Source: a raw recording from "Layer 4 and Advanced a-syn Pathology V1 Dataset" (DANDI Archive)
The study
Alpha-synuclein preformed fibrils, which seed Lewy-like aggregates, were injected into mouse primary visual cortex (V1), and neuronal calcium was imaged there in vivo months later. The files do not say whether this mouse received fibrils or was a control.

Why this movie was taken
It is one of many recordings collected to follow activity in layer 4 (3-6 months after injection) and, in other mice, at a later stage of pathology. Nobody chose it for what it shows, so it may be uneventful. It is a visual stimulation run (DG, read as drifting gratings) in a live Scnn1a-Cre:GCaMP8s mouse, 6 months after injection; stimulus times are not stored. Two-photon imaging shows GCaMP8s, a calcium indicator mainly in layer 4 excitatory neurons; it brightens when they fire and does not label aggregates. Left: fluorescence, fixed contrast. Right: same field, dF/F against each pixel's 30th percentile in this clip, 0% (black) to +59% (white); fine speckle is noise and embossed edges are tissue motion. Excerpt of raw frames 770-1369 of 1500, 10 Hz, 4 averaged per frame (about 0.4 s per frame), 0-59.6 s, rigidly aligned, lightly smoothed; bleaching not corrected. Scale not recorded; the picture may be rotated or mirrored.

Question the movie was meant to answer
Do the labelled neurons in V1 change in calcium signal during the visual stimulation run, and if so which ones, when, and how strongly?

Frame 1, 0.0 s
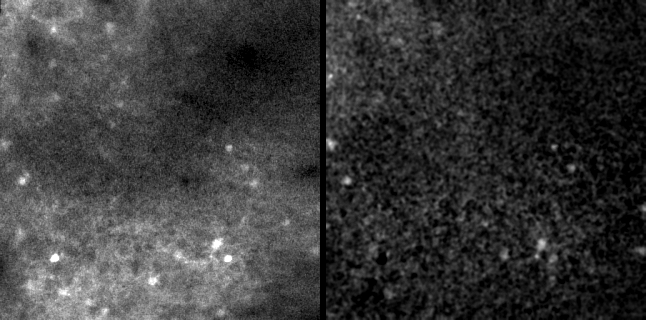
Layer 4 of this mouse's visual cortex is mostly near its baseline, with a few scattered neurons carrying raised calcium. Scnn1a-expressing excitatory cells here normally receive thalamic input relaying the retinal image and pass it to other layers. When they spike, calcium enters through voltage-gated channels, GCaMP8s binds it and brightens, and fluorescence then falls as calcium is cleared. In other work, gratings drive about half of V1 cells overall and nearly twice as large a share in layer 4 as in superficial layer 2 (PMC7092962), each cell according to orientation, direction and receptive-field position. This run probes that recruitment, and the wider study asks whether alpha-synuclein pathology alters it; this mouse's treatment is unknown.

Small bright spots, probably somata, stand out from a diffuse haze of labelled dendrites and axons, while the dim swath through the upper field is probably shadowed by overlying vessels. In dF/F, a cell near the left edge, a cluster in the lower field, a neighbouring pair right of centre and a few cells at the margins sit above baseline. One of the brightest cells, lower left, is instead at or below its own baseline, so steady brightness, which may reflect indicator level or resting calcium, does not identify current firing. The neuropil at upper left is faintly raised, perhaps from shared local input. Without stimulus times, none of this can yet be called visually evoked.

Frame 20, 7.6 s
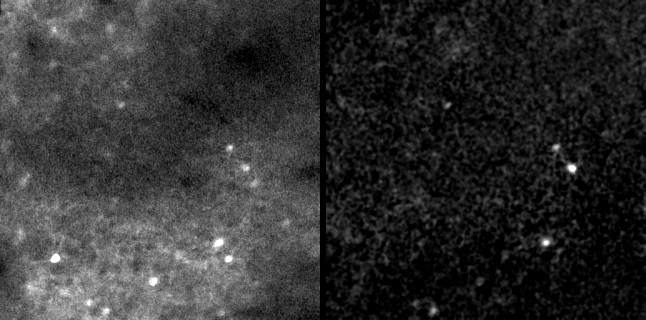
Activity in this layer 4 population passes between small groups of cells, with no field-wide burst of somata. The cells near the left margin that started raised fade to baseline by about 2.4 s, as expected when firing stops and calcium is cleared. A neuron right of centre is raised from about 1.6 s, stays elevated and is strongest at 7.6 s, about 50% above its surroundings, which suggests repeated or sustained spiking; its upper neighbour is raised less strongly. A lower-field cell flares at 3.6 to 4.0 s and declines slowly, still holding about a third of its peak at 6.4 s, so further spikes probably prolong the decay. An upper-left neuron is moderately raised from about 2 s and peaks at 5.6 s. At 7.6 s a cell in the lower cluster is raised, along with one at the bottom edge. Different visual tuning could produce this turnover, but so could spontaneous or behaviour-linked activity.

The haze of dendrites and axons between the somata also rises and falls across the field, peaking at 4.0 s and rising again by 7.2 s. The very bright lower-left soma stays at baseline through the 4.0 s peak, and another bright soma gains much less than the tissue around it, so this is not simply a brightness change of the whole image. Neuropil calcium probably carries most of it: in other V1 recordings, neuropil signal is coherent over at least 200 micrometres and responds reliably to gratings (PMC5519560). A depth shift could still add to it.

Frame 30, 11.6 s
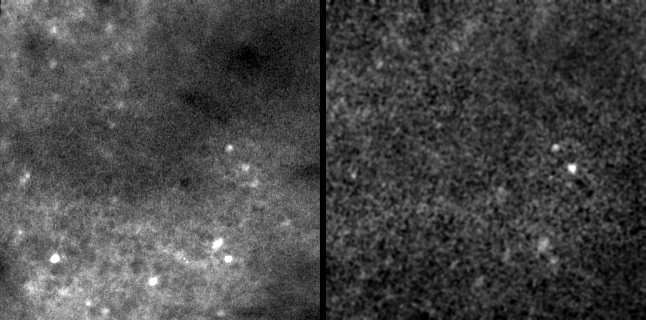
Firing in this part of layer 4 has narrowed mostly to two neighbouring cells right of centre, while the others active at 7.6 s fall quiet. The lower-cluster cell holds its calcium through 8.4 s, dims at 8.8 s and is near baseline by 9.6 s, consistent with a burst ending and calcium being cleared. The bottom-edge cell fades sooner, and a second lower-cluster cell is raised only briefly at 9.2 s. Both neighbours lose signal together between 8.4 and 9.6 s, the lower from about 53 to 26% above its surroundings and the upper from about 42 to 27%. Only the lower then climbs back, to about 41% at 11.6 s, while the upper stays near 25 to 30%. The common decline could reflect shared drive, but the lower cell's recovery needs spiking of its own, probably in repeated bouts.

Neuropil dF/F falls at 8.8 s and rises at 10.4 and 11.6 s. The lower cell's rebound remains after its local surroundings are subtracted, so shared neuropil signal does not explain it. The lower-cluster and left-margin signals at 11.6 s are faint, and are weak evidence of new firing.

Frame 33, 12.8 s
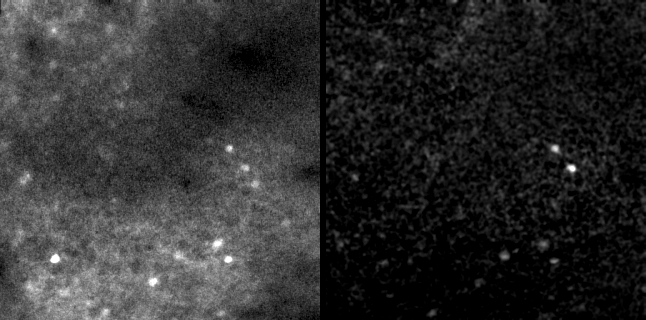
The neighbouring pair right of centre keeps its calcium high while the surrounding layer 4 signal falls, so these two neurons are probably still spiking. Both stay bright as neuropil dF/F peaks at 12.0 s and drops sharply by 12.8 s, most in the lower field, so neuropil signal spilling onto the somata cannot account for them. The upper partner is clearly stronger at 12.0 s than at 11.6 s and remains raised, so the two overlap more closely now, perhaps through common drive. The neuropil peak follows those at 4.0 s and near 7 to 8 s, a spacing of roughly 4 s that regularly timed gratings could produce.

In the lower field, a cell just left of the cluster flares at 12.0 s and has dimmed by 12.4 s, leaving a residue at 12.8 s. The cluster cell, faint at 11.6 s, also brightens at 12.0 s and then fades. Brief bursts followed by calcium clearance fit both. The very bright lower-left soma stays near its own baseline and looks dark only against the brighter neuropil around it, as a silent cell would, so it gives no firm sign of a focus shift. The left-margin cell shows no sustained response.

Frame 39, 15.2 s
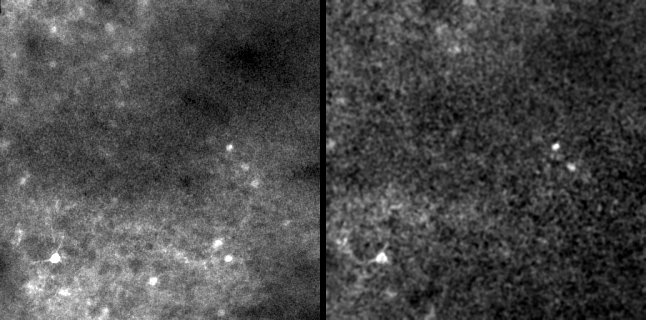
The bright lower-left neuron now gains calcium signal, while the pair right of centre lets its signal fall and then partly recovers it. The lower-left cell climbs in steps from 13.6 s, is clearly raised by 14.8 s and peaks at 15.2 s, when thin processes, probably dendrites, appear leading left and upward from its soma. A burst could do this: in other cortical neurons, back-propagating spikes open calcium channels in dendrites as well as the soma. But tissue moving in depth could also bring those dendrites into focus, and texture nearby changes too, so this is a probable rather than proven response.

The pair fades from 13.2 to 14.4 s without a matching background fall, consistent with reduced firing and calcium clearance. The upper partner rebounds more strongly by 15.2 s, reversing their ranking and favouring separate spiking. Neuropil signal also rises after 14.4 s, but the upper cell's gain, from about 20 to 35% above its surroundings, outlasts its subtraction. The bottom-edge signal at 14.0 to 14.8 s is brief and smeared, so motion is likely.

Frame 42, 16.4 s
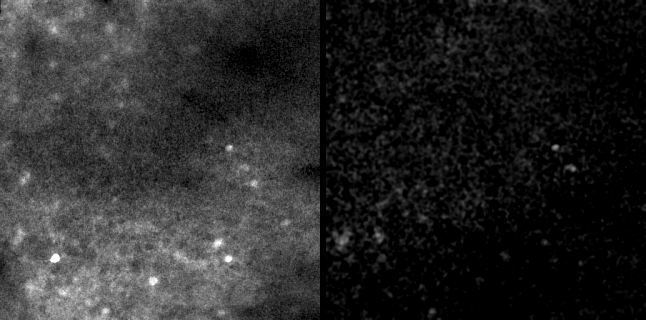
The lower-left neuron quickly loses the calcium signal it gained at 15.2 s. Its soma is clearly dimmer at 15.6 s, weak at 16.0 s and barely above baseline by 16.4 s, while its processes mostly disappear within the first 0.4 s. A short burst followed by calcium clearance fits, and thin dendrites can clear calcium faster than a soma because of their larger surface relative to volume. But the left-margin patch changes from fine texture to a diffuse glow as the dendrites vanish, so tissue moving in depth probably contributes, making the burst reading less secure.

That patch and a small spot just above the lower-left cell stay raised as background dF/F drops sharply at 16.4 s, most in the lower and right field. They could be weakly active cells or out-of-focus tissue brought into the plane. The pair right of centre fades but remains above its surroundings. Part of its decline follows the shared drop, so the cells need not have stopped firing.

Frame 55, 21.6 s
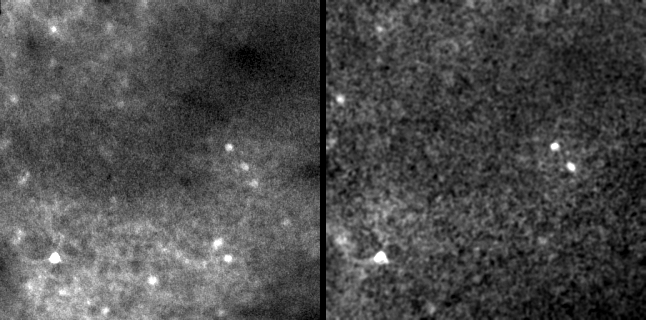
The pair right of centre takes calcium back up, most likely through renewed spiking. Both cells are brighter by 18.0 s, the lower one especially, while the background on their side is still dark, and they stay well above their surroundings through the 20.8 s dip. In the lower cluster, the upper-left cell flares at 20.0 s, is weak by 20.8 s and is near baseline at 21.6 s despite a raised background, which fits a brief burst and calcium clearance.

The lower-left neuron rises at 17.6 s, dips at 18.4 s, holds a strong signal from 18.8 to 20.0 s and sags by 20.8 s. It then brightens sharply at 21.6 s as the leftward and upward processes seen at 15.2 s return. Their recurrence supports their being its dendrites. An upper left-margin cell brightens at 19.2 and 21.6 s too. Another left-margin cell is raised at 16.8 s and weakly at 20.8 s, when the lower-left neuron is weaker, but also at 18.8 s, when it is strong. Separate firing explains these signals at least as well as tissue shifting in depth, which may still contribute.

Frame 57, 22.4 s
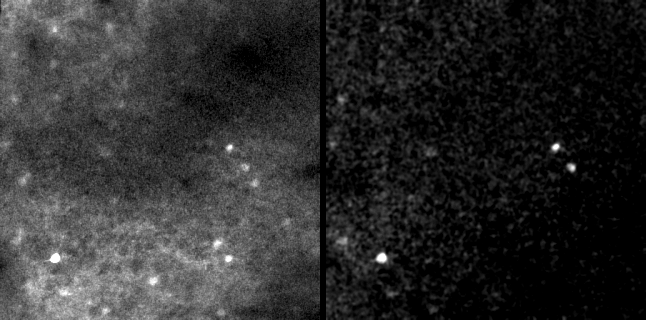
The lower-left neuron keeps high somatic calcium as the shared neuropil signal falls, which strengthens the case that it is really firing. Its soma still reaches the top of the dF/F range at 22.4 s, although surrounding dF/F drops at 22.0 s and again, more steeply, by 22.4 s. After 15.2 s, by contrast, the soma lost about a third of its signal in the same 0.4 s in which its processes vanished.

At 22.0 s its leftward process persists, and a thin upward process seems to lead toward faint branches, probably more of its dendritic arbor. Nearly all of this is gone 0.4 s later. Faster dendritic clearance would fit, but the neuropil drop or a small focus shift could also hide such thin, weak structures.

The pair right of centre also stays active above the dark surround: the upper cell holds its signal while the lower one dims by 22.4 s, again suggesting separate spiking. The upper left-margin cell fades steadily, with the background fall probably exaggerating its loss.

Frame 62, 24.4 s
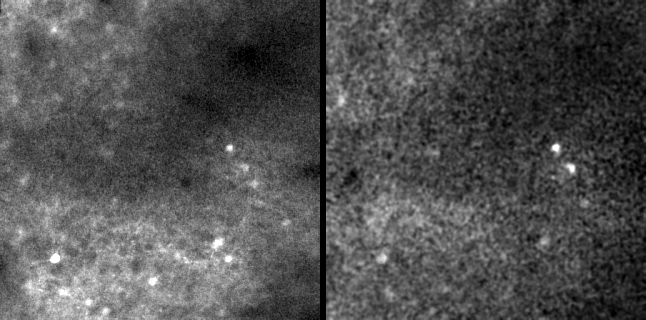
The lower-left neuron has probably reduced its firing sharply and is clearing calcium. Its soma stays at the top of the dF/F range through 22.8 s, shrinks and dims by 23.2 s, and is down to about half its peak at 24.0 s. Because this decline begins while neuropil dF/F is rising, it is the cell's own change rather than the shared swing. Its slight recovery at 24.4 s comes with a sharp field-wide rise, so it is poor evidence of new spikes.

A small focus shift may have added to the loss: around 23.6 s a nearby left-margin spot fades and another left-margin cell drops below its baseline.

The pair right of centre remains active. The lower partner regains its signal by 22.8 s, and both hold it through the darker background at 24.0 s, consistent with continued spiking. The upper-left cell of the lower cluster becomes faintly raised from 23.6 s, perhaps through weak firing.

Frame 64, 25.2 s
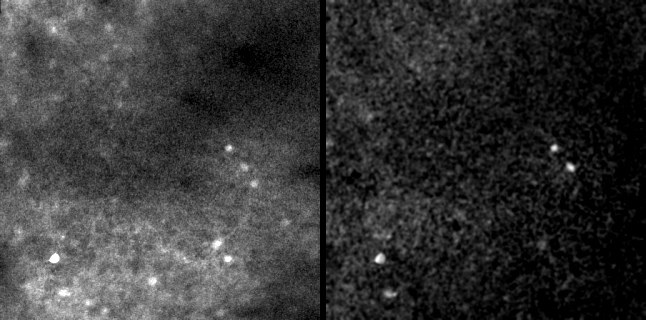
The lower-left neuron probably starts a new burst before its last calcium rise has cleared. Its soma brightens with the neuropil at 24.4 and 24.8 s, then stays high at 25.2 s while neuropil dF/F collapses. Measured against its surroundings, its signal climbs from about 22% at 24.4 s to 39% at 25.2 s, so the shared swing cannot explain it.

A smaller cell just below it brightens at 24.8 s and also outlasts the background fall, which could mean shared drive. But its signal looks smeared sideways, and a short streak appears above the larger neuron at 25.2 s as fine structure nearby shifts, so tissue movement probably contributes. The leftward and upward processes do not clearly return.

The pair right of centre remains active; the upper cell dims somewhat by 25.2 s, partly with the shared drop. The upper-left cell of the lower cluster stays only faintly raised.

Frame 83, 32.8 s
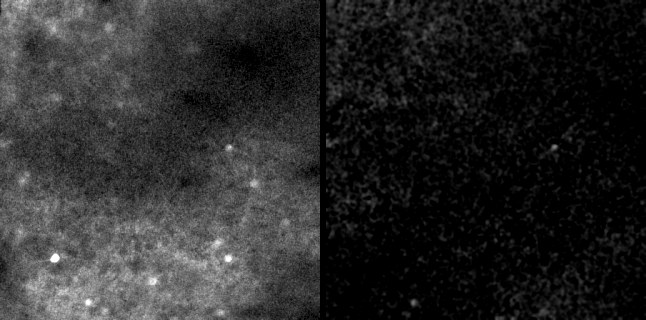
The layer 4 cells that dominated this stretch have largely stopped firing and are clearing calcium, leaving the population close to baseline. The lower-left neuron first loses more than half its signal by 26.0 s, then jumps back to saturate the dF/F range at 26.4 s with a short leftward process, so it probably fires a separate burst. The small cell below it is weak at that moment, which weakens the idea of shared drive, although it brightens briefly again at 26.8 s. The lower-left soma then dims by 27.6 s and is almost at baseline by 30.4 s. Its crescent at 28.8 s suggests displacement as well as residual calcium.

The pair right of centre is strong at 26.4 s but much weaker at 27.6 s against a still-raised background, so its decline is probably a real drop in spiking. The lower partner does not recover; the upper keeps only a weak signal, perhaps from occasional spikes.

A left-margin cell flares at 26.8 to 27.2 s. The bottom-edge cell is raised from 26.8 s, peaks at 28.0 s and survives the background collapse at 28.8 s. It has faded by 30.4 s, and a neighbour brightens by 31.6 s. That could be sequential weak firing or a focus shift.

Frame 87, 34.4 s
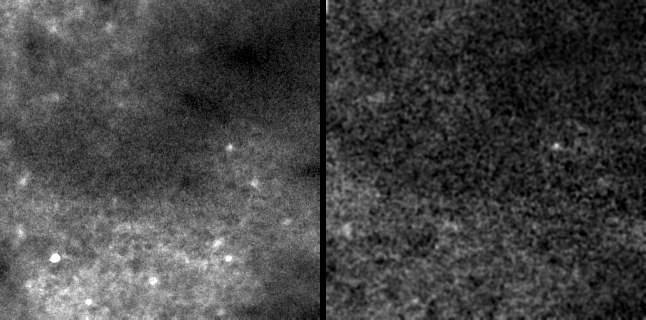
Most of the layer 4 population stays quiet, but the upper partner right of centre probably fires a short burst. Its signal is weak through 33.6 s, jumps at 34.0 s and is already lower at 34.4 s, although neuropil dF/F is still rising. That opposite course points to the cell's own calcium, and the quick partial fall fits a few spikes followed by clearance, which GCaMP8s is fast enough to follow. The lower partner does not join in, so the two can clearly fire separately.

The lower-left neuron stays near its baseline despite the brighter background. The cell near the bottom edge, weakly raised through 33.6 s, is harder to pick out by 34.4 s but remains somewhat above its surroundings, so the brighter neuropil hides it more than any loss of firing.

The diffuse rise from 34.0 s spans the field and is strongest at the left and lower side. Shared neuropil activity is its likeliest source, because the bright lower-left soma does not rise with it; a small depth change could contribute. A left-margin spot above the lower-left neuron brightens within it at 34.4 s, either weak firing or a focus shift.

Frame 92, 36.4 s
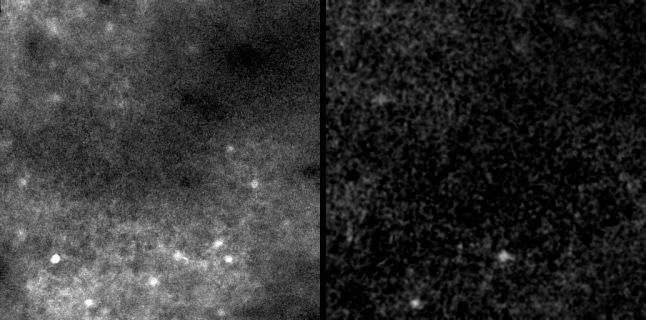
Activity shifts from the upper partner right of centre to two lower-field neurons. The upper partner dims to a trace by 35.6 s and merges with its surroundings by 36.0 s. Neuropil dF/F falls sharply at first but then partly recovers while this cell keeps fading, so it has probably stopped firing and is clearing calcium.

The bottom-edge neuron remains weakly raised after the background falls, then brightens by 36.0 and 36.4 s. The cell just left of the lower cluster emerges by 36.0 s and strengthens at 36.4 s as background dF/F drops again, so both probably fire. Their overlap could reflect shared input, but their different onsets do not require it. A third neuron just below the pair, steadily bright in fluorescence, shows only a faint, brief rise at 36.0 s, while the lower partner itself stays at baseline.

The lower-left neuron's crescent from 34.8 to 35.6 s suggests displacement, not firing. The left-margin spot disappears by 34.8 s, weakening its reading as activity.

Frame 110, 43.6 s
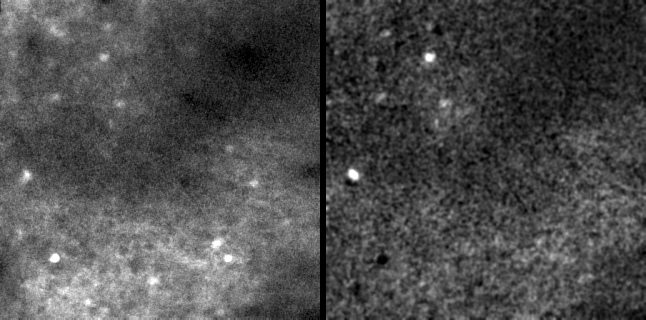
Activity moves from the lower field to cells at the left and upper left. The two neurons raised at 36.4 s are near baseline by 37.6 s, although the bottom-edge one rises again at 40.0 to 40.8 s. The upper-left cell of the lower cluster flares at 40.0 s, persists more weakly at 41.2 s and is gone by 42.4 s, consistent with another short burst and calcium clearance.

A left-margin cell rises from 41.6 s, reaches the top of the dF/F range at 42.4 s and holds it to 43.6 s, its fluorescence nearly doubling. An upper-left neuron joins, rising at 42.0 s, easing and then climbing to a strong signal by 43.6 s, and a second upper-left cell flares at 42.8 to 43.2 s. All stand well above the rising neuropil, so firing is the likeliest cause. The spot just below the left-margin cell was raised near 39 s and has since returned to its usual fluorescence.

The lower-left neuron's slight signal from 38.8 to 41.6 s is partly crescent- or ring-shaped, so displacement probably contributes. By 43.6 s it is near its own baseline and looks dark against brighter neuropil, as a silent cell would. A depth change could add to these signals but is not needed. The pair right of centre stays quiet.

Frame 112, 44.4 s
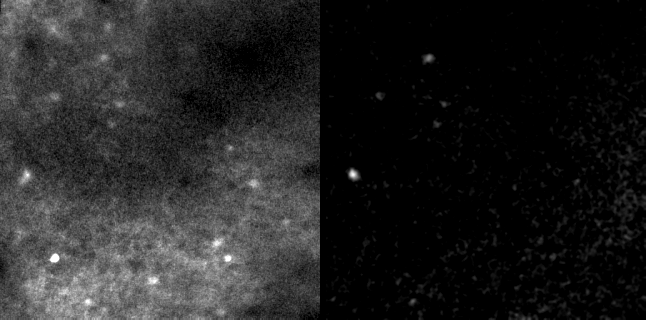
The left-margin cell keeps high calcium while its surroundings darken, so it is probably still firing or only beginning to clear calcium from a recent burst. It stays near the top of the dF/F range at 44.0 s and remains the strongest signal at 44.4 s, after neuropil dF/F has collapsed across almost the whole field. The upper-left neuron weakens slightly by 44.0 s and clearly by 44.4 s. The shared drop exaggerates that loss, but it stays above its surroundings, as do three fainter upper-left spots, which may be weakly active cells.

The lower-left neuron's dark deficit shrinks at 44.0 s and disappears by 44.4 s simply because the neuropil around it falls toward zero while its own signal stays at baseline. This fits a silent soma within active neuropil and gives no evidence of tissue returning to an earlier depth. The diffuse signal fades last on the right, too broadly to assign to particular cells.

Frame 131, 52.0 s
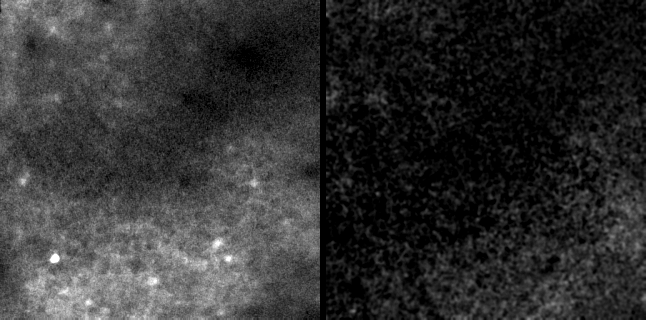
This layer 4 population falls quiet, with no cell clearly standing above its surroundings by 52.0 s. The left-margin cell is the last strong signal: only a trace remains at 45.6 s and it is at or near baseline by 46.8 s, consistent with firing ending and calcium being cleared. A neighbouring spot just below persists in fluorescence, as a separate, steadily bright soma would. The upper-left cells disappear over the same steps, but the background is then so low that weak firing could be hidden.

The larger event is a fall in the whole field's fluorescence, by about 29% between 43.6 and 45.6 s. One steadily bright neuron just below the right-of-centre pair keeps its fluorescence, and the darkest vessel region falls only about half as much, so a loss of neuropil calcium fits better than a uniform dimming; a depth change may add to it. That same neuron looks weakly raised at 49.6 s because the tissue around it is dark, not because its own fluorescence rises. The lower cluster's upper-left cell shows an uncertain rise at 51.2 s.

The diffuse return by 52.0 s, strongest at the right and lower side, is probably neuropil signal recovering rather than newly recruited somata.

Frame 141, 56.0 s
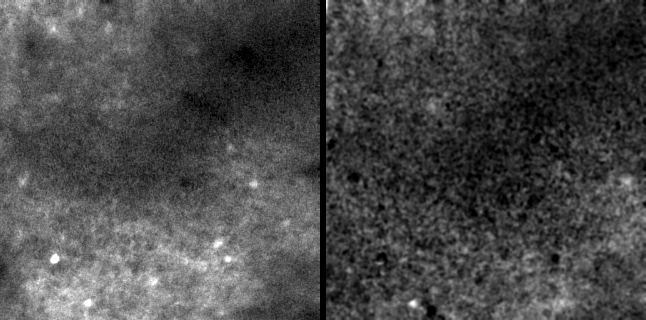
A neuron near the bottom edge, below and to the right of the lower-left neuron, probably resumes firing as most other layer 4 cells stay quiet. Its soma is faintly raised at 53.6 and 54.0 s despite a dark background, weakens by 54.8 s, then climbs to the strongest signal by 56.0 s. The dark deficit beside it is another bottom-edge soma, active earlier and now near baseline amid brighter neuropil. The lower-left neuron's small rise at 53.6 to 54.0 s thins to a crescent by 55.2 s and is near baseline at 56.0 s, so displacement probably contributes and a burst is doubtful.

Neuropil dF/F collapses at 52.8 s and is highest at 56.0 s, yet the lower-left, left-margin and one lower-cluster somata then appear dark. That argues against a uniform brightness change and supports neuropil activity around silent somata, perhaps with a small depth shift. A diffuse right-margin spot at 56.0 s may be a weakly active cell.

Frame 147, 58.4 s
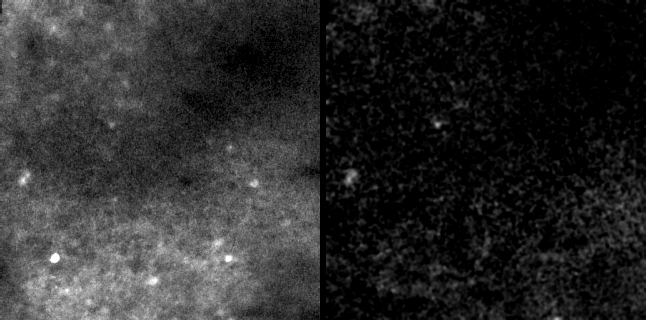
Two small groups of cells take turns as the layer 4 background falls. The bottom-edge neuron loses nearly half of its signal above surroundings by 56.4 s and its soma is hard to find by 58.4 s; a burst ending fits, though movement out of focus may add to the loss. The lower cluster's upper-left cell flares weakly at 56.8 s and is gone by 57.6 s, and a small cell below the right-of-centre group flares at 57.2 s; both could be brief bursts or brief shifts into the plane.

A left-margin cell then climbs from baseline at 56.0 s to a clear signal at 58.0 and 58.4 s, as does a smaller upper-left spot first faint by 57.6 s. Both rise while neuropil dF/F falls, so the shared swing cannot create them, and firing is plausible. The dark deficits at other lower-field somata fade by 58.4 s, mainly because the neuropil around them has fallen. One lower-cluster soma also gains slightly and two adjacent left-margin somata brighten nearly together, so some refocusing may contribute. The right-margin spot fades by 56.8 s, leaving little evidence of sustained firing.

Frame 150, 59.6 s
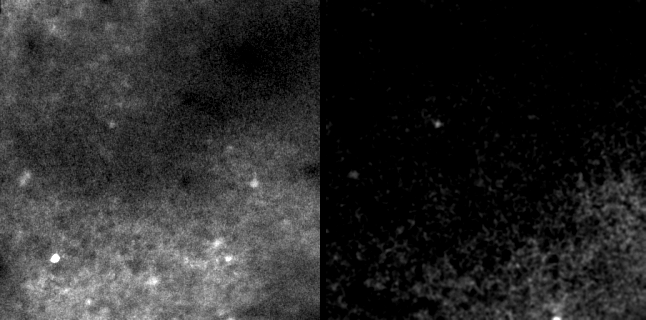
The left-margin cell probably stops firing and clears calcium, while a neuron cut by the bottom edge, below the lower cluster, may begin a burst. The left-margin cell is strongest at 58.8 s, still clear at 59.2 s and only a trace by 59.6 s. The background beside it falls below baseline too, so part of that loss may be shared. The bottom-edge neuron, unsteadily raised at 58.4 to 59.2 s, becomes the strongest signal at 59.6 s as surrounding dF/F falls. Firing is plausible, but movement could also bring more of its soma into view.

Movement is likely: edge-like streaks appear at the lower-left neuron and lower-right cluster soma at 58.8 s, when several bright somata gain together as the neuropil stays low. The cluster soma is a dark deficit in dimmer fluorescence by 59.6 s. The small upper-left spot persists, perhaps weakly active. Diffuse signal lasts longest at lower right, too broad to assign to cells.

Overall, individual layer 4 neurons probably fired in turn, but without stimulus times none can be called visually evoked.

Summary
Layer 4 excitatory neurons normally relay thalamic visual input into the cortical column. Each spike admits calcium, GCaMP8s brightens, and the signal falls as calcium is cleared. Here a few neurons probably fired in turn, with no clear field-wide burst of somata. The pair right of centre was raised from the first seconds and stayed active to about 26.8 s, then faded; its upper member flared alone at 34.0 s. The bright lower-left neuron rose at 15.2 s, from 17.6 to 22.8 s, near 25 s and at 26.4 s, then returned to baseline by about 30.4 s. Lower-cluster cells gave brief flares, for example at 12.0, 20.0 and 40.0 s. The left-margin cell led from 42.4 to 44.4 s, with upper-left neurons active beside it, and rose again near 58 s. The field's fluorescence then fell by about 29%, and somata were nearly quiet at 52.0 s. Bottom-edge cells were raised at 28.0, 36.4, 56.0 and 59.6 s. Throughout, the haze of dendrites and axons rose and fell together. Some steadily bright somata followed it weakly, so it is probably mostly neuropil calcium, although small movements make several late rises uncertain.

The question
Partly. Some labelled neurons change their calcium signal during the run. The best cases are the right-of-centre pair, the lower-left neuron and the left-margin cell: the first three stand out at 25.2 s while the neuropil falls, and the left-margin cell nearly doubles its fluorescence by 44.0 s. Parts of all four reach the top of the display, at least +59% dF/F. As for a visual cause, the neuropil swing contains a 4.0 s rhythm of about 4% in either direction. Two other runs from this mouse, one from a month earlier, show the same rhythm at the same phase after recording start, within about 0.1 s. Chance agreement is very unlikely, so something on a fixed schedule drives it, and regularly timed gratings are the simplest candidate. Stray screen light would add as much to vessels as to tissue, but the rise in the darkest vessel region is only about a quarter of that in typical tissue. Without stored stimulus times this remains an inference. Single cells are less clear: only three of twelve tested neurons showed a suggestive 4 s component, and tuning cannot be read. Nor can one mouse of unknown treatment reveal an effect of pathology.

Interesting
1. The right-of-centre neurons share a roughly 25 s active period, with some dips in common and some rebounds separate. They may share input or a behavioural state while differing in tuning. I am fairly confident of the activity, but not of its cause. Aligning traces to grating direction, running and pupil size would test this.

2. The lower-left neuron is persistently bright yet still shows large calcium rises. It may express more indicator, or hold higher resting calcium, possibly from cellular stress. The rises are probably real; the cause of the brightness is open. Lifetime imaging of a suitable calcium sensor, nuclear-filling checks and later phospho-synuclein staining of the same cell could separate these.

3. Neuropil may report the stimulus here more reliably than the few active somata do. In layer 2/3, neuropil responds to gratings more strongly and reliably than neighbouring cells (PMC5519560). The 4 s rhythm fits, and the lower-cluster cell's flares near 8, 12, 20, 24 and 40 s fall close to it. I am confident of the rhythm, moderately confident that it is visual, and unsure about the cell. The slower swings, including the large fall after 43.6 s, could reflect arousal, depth drift or blood volume. Stimulus logs, blank-screen runs and a calcium-insensitive red label would separate these.

